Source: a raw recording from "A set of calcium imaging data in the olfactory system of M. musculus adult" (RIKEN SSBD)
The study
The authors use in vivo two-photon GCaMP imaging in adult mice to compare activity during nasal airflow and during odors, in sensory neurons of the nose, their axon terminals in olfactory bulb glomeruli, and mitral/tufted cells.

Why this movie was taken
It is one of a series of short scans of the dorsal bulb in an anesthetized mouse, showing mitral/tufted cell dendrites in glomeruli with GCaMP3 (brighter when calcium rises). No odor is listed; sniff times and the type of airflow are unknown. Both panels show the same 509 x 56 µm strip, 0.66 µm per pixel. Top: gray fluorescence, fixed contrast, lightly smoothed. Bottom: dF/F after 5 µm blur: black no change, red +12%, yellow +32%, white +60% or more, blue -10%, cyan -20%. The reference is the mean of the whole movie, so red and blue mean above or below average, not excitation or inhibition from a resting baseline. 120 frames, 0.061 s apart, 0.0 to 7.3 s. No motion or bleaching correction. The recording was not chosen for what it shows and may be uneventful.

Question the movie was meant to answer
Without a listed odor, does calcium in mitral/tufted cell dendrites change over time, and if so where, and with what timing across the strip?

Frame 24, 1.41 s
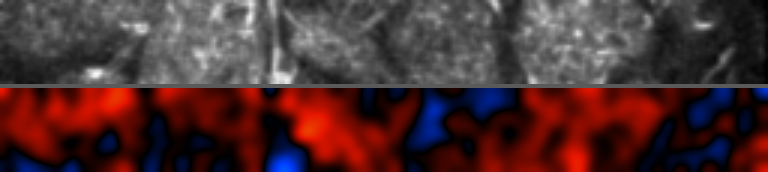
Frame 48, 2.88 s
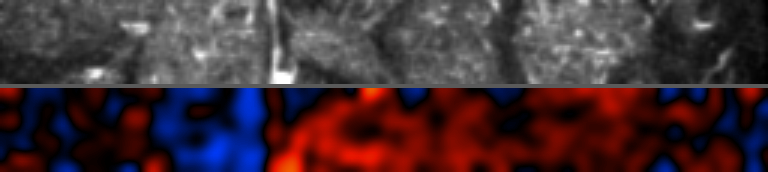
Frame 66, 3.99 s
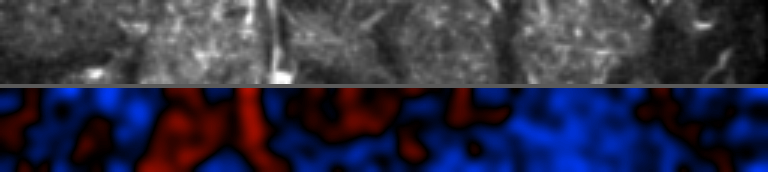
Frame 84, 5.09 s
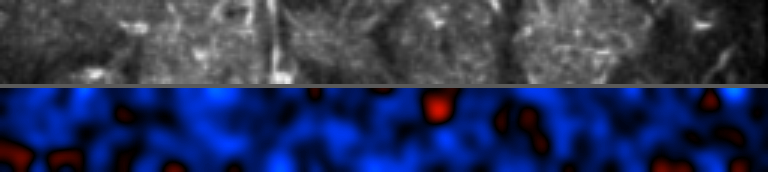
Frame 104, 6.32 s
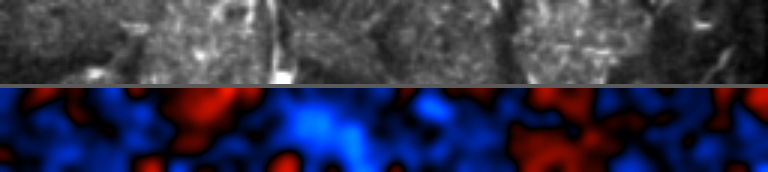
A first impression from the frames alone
A small element switches on for half a second or more, twice, outlasting the rhythm of its own glomerulus. One spot brightens abruptly near 1.53 s and stays up to about 2.3 s. It does so again from about 5.0 to 5.4 s, when it stands out at 5.09 and 5.21 s while the surrounding tufts are below average. Between and after episodes it lies below its movie average, as expected if the mean includes two high states. A sister tuft driven only by the shared breath-timed input should oscillate with its neighbours. Inference: a plateau or sustained discharge in one dendrite or small juxtaglomerular cell, partly decoupled from the glomerulus. A structure entering focus remains possible, though the abrupt first onset fits slow drift poorly.

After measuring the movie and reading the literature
Nerve-cell speck stays lit across several breaths
In one anesthetized mouse recording, one speck about 5 micrometres wide inside a glomerulus (a ball of nerve endings serving one type of smell receptor) brightened twice, once for roughly two cycles of the ball's own weak 2.9-per-second pulse and once less evenly, most likely because one or two cells were briefly more active.

What is untested comes first. There is no z-stack, calcium-insensitive marker, breathing record or voltage, so cause and cell type are inferred. The claim covers one spot, two brightenings and one movie.

A mouse glomerulus holds the dendritic tufts of tens of mitral and tufted cells sharing one kind of receptor input. Here the middle glomerulus's pooled signal rises and falls weakly at 2.9 Hz, presumably with breathing. One structure in it, about 5 um wide, jumps by 39% within one 61 ms frame at 1.53 s and stays up until 2.3 s, about 2.3 cycles. From 4.97 s it rises more gradually, and exceeds half-height for only 0.49 s, or 1.4 cycles. So "outlasting the rhythm" is clear for one of two events.

Tested against every place and time window, the spot has the largest single rise and the largest repeated rise in the strip. The margin for the repeat is modest: 0.29 against 0.22 elsewhere and 0.26 in the inverted scan. Two adjoining elements take part: the first event is almost confined to the lower one, while in the second the upper follows about two frames later. The signal between events is not uniformly low.

An optical cause is unlikely but not excluded. Moving the mean image two pixels alters the spot by at most 14%, and 74 other structures vary no more than in control windows. One far structure rises 18% in the second event beside a 0.16-pixel shift, but correlations with distant structures are at chance. Smoothing or the whole-movie reference could not make a local one-frame step, and I measured the gray panel.

Three local events in the other two strips last 0.86-0.92 s without matching motion. Neither strip shows such an element against its own glomerulus's rhythm, so the specific finding is not replicated.

The likeliest account is a burst or sustained discharge in one or two labelled cells. In the first event the rapid fall and small ripple argue against brief bursts fused by slow GCaMP3, although that model is simplified and a decay near 0.5 s would fit. Both onsets lie on glomerular peaks, which favours breath-triggered bursts but is only two events. A membrane plateau is not shown.

The nearest paper opened, PMC6597857, shows sister tufted cells of one glomerulus differing in timing and duration during odor. Adjacent mitral cells burst asynchronously, and bursting or plateau-firing glomerular cells are known in slices. What is left as new is a single odor-free example in a fine element. The probable source, Iwata and colleagues 2017, could not be read.

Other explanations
1. Separate bursts on successive breaths, fused by slow GCaMP3 (about 20% of the calcium account). For: 2 of 2 onsets on glomerular peaks; episode 2 is graded. Against, for episode 1 only: the signal loses over half its height in one frame after frame 38, suggesting decay of 0.2 s or faster, which for brief 0.1 s bursts every 0.35 s would leave ripple SD of at least 0.14; observed 0.062, with frame noise 0.046-0.060. A simplified model; longer bursts or dye saturation would reduce ripple, and decay near 0.5 s would fit it (0.057). Not tested for episode 2.

2. Intrinsic plateau or upstate (about 20%). For: square first episode; plateau-spiking microglomerular cells (PMC6096045) and mitral upstates (cited in PMC4254087). Against: no voltage; episode 2 not square; such interneurons should not be labelled if expression is limited to M/T cells, known only from the dataset description.

3. Two cells, A in both episodes and B only in the second. For: shapes differ. One cell with a spreading second event is not excluded.

4. Focus change, axial motion or an object moving in (about 10%). For: +0.18 at (125,25) and a 0.16 px tile shift in episode 2. Against: 74 structures at control variability; companion correlations no greater than chance. Motion confined to the spot is not excluded by one plane.

5. Moving debris or processing (about 5%). Against: fixed place with structure visible before and after; visible in the gray panel.

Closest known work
Nearest: PMC6597857 (passages opened): in vivo imaging; sister superficial tufted cells of one glomerulus differ in inhalation-linked latency and duration. Same: diversity within a glomerulus. Differs: odor-driven, somata, inhalation-averaged. Left as new: only an example without listed odor, in a fine element, in single frames, beside its own glomerulus's rhythm.

PMC4254087 (opened): anesthetized rat mitral cells; spontaneous bursts asynchronous even between adjacent cells sharing respiratory drive. Differs: typically over 100 s, spikes, parent glomerulus not established.

PMC6096045 (opened): slice; bursting external tufted and plateau-spiking microglomerular cells. Differs: in vitro, no imaging.

PMC8059884 (opened): spontaneous glomerular glutamate and calcium transients without odor. Differs: whole glomerulus.

PMC7378796 (opened): GCaMP6f; 67.5% of TCs and 17.8% of MCs sniff-locked. Differs: somata, averages.

PMC13116878 (opened): elements in one glomerulus have similar basal calcium. Differs: awake, slower.

PMC3578271 (opened): no spontaneous neuropil transients apart from deep breaths, with bolus-loaded dye.

PMC6620393 (opened): slice; spontaneous bursts in external tufted cells.

PMC3610170 (opened): sniff-locked odor responses, population level. PMC5890244 (abstract only): sister cells respond diversely to odors.

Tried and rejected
Could not be run: z-stack, structural marker, breathing comparison, electrical recording, re-imaging of the same spot.

Rejected: in-plane motion; global defocus, no specific change; neighbour sharpness; repeated frames and saturation; companion structures, at chance correlation.

Came out unhelpful or against: breath ripple on the plateau not resolvable, r = -0.29 and 0.13. First strip-wide detector not specific in the main movie: negative z 32 against positive 27. Fair scan gives a smaller margin for the repeat (0.29 against 0.22, inverted 0.26) than the spot-chosen windows did. Episode 2 spans only 1.4 cycles at half-maximum. _48 gave no reliable rhythm (1.2 Hz, weak).

Processing: display smoothing spreads an event by a pixel or two, and a whole-movie mean shifts apparent baseline, but neither makes a 61 ms local step; the gray panel, not the dF/F panel, was measured. Last search refused, limit reached.

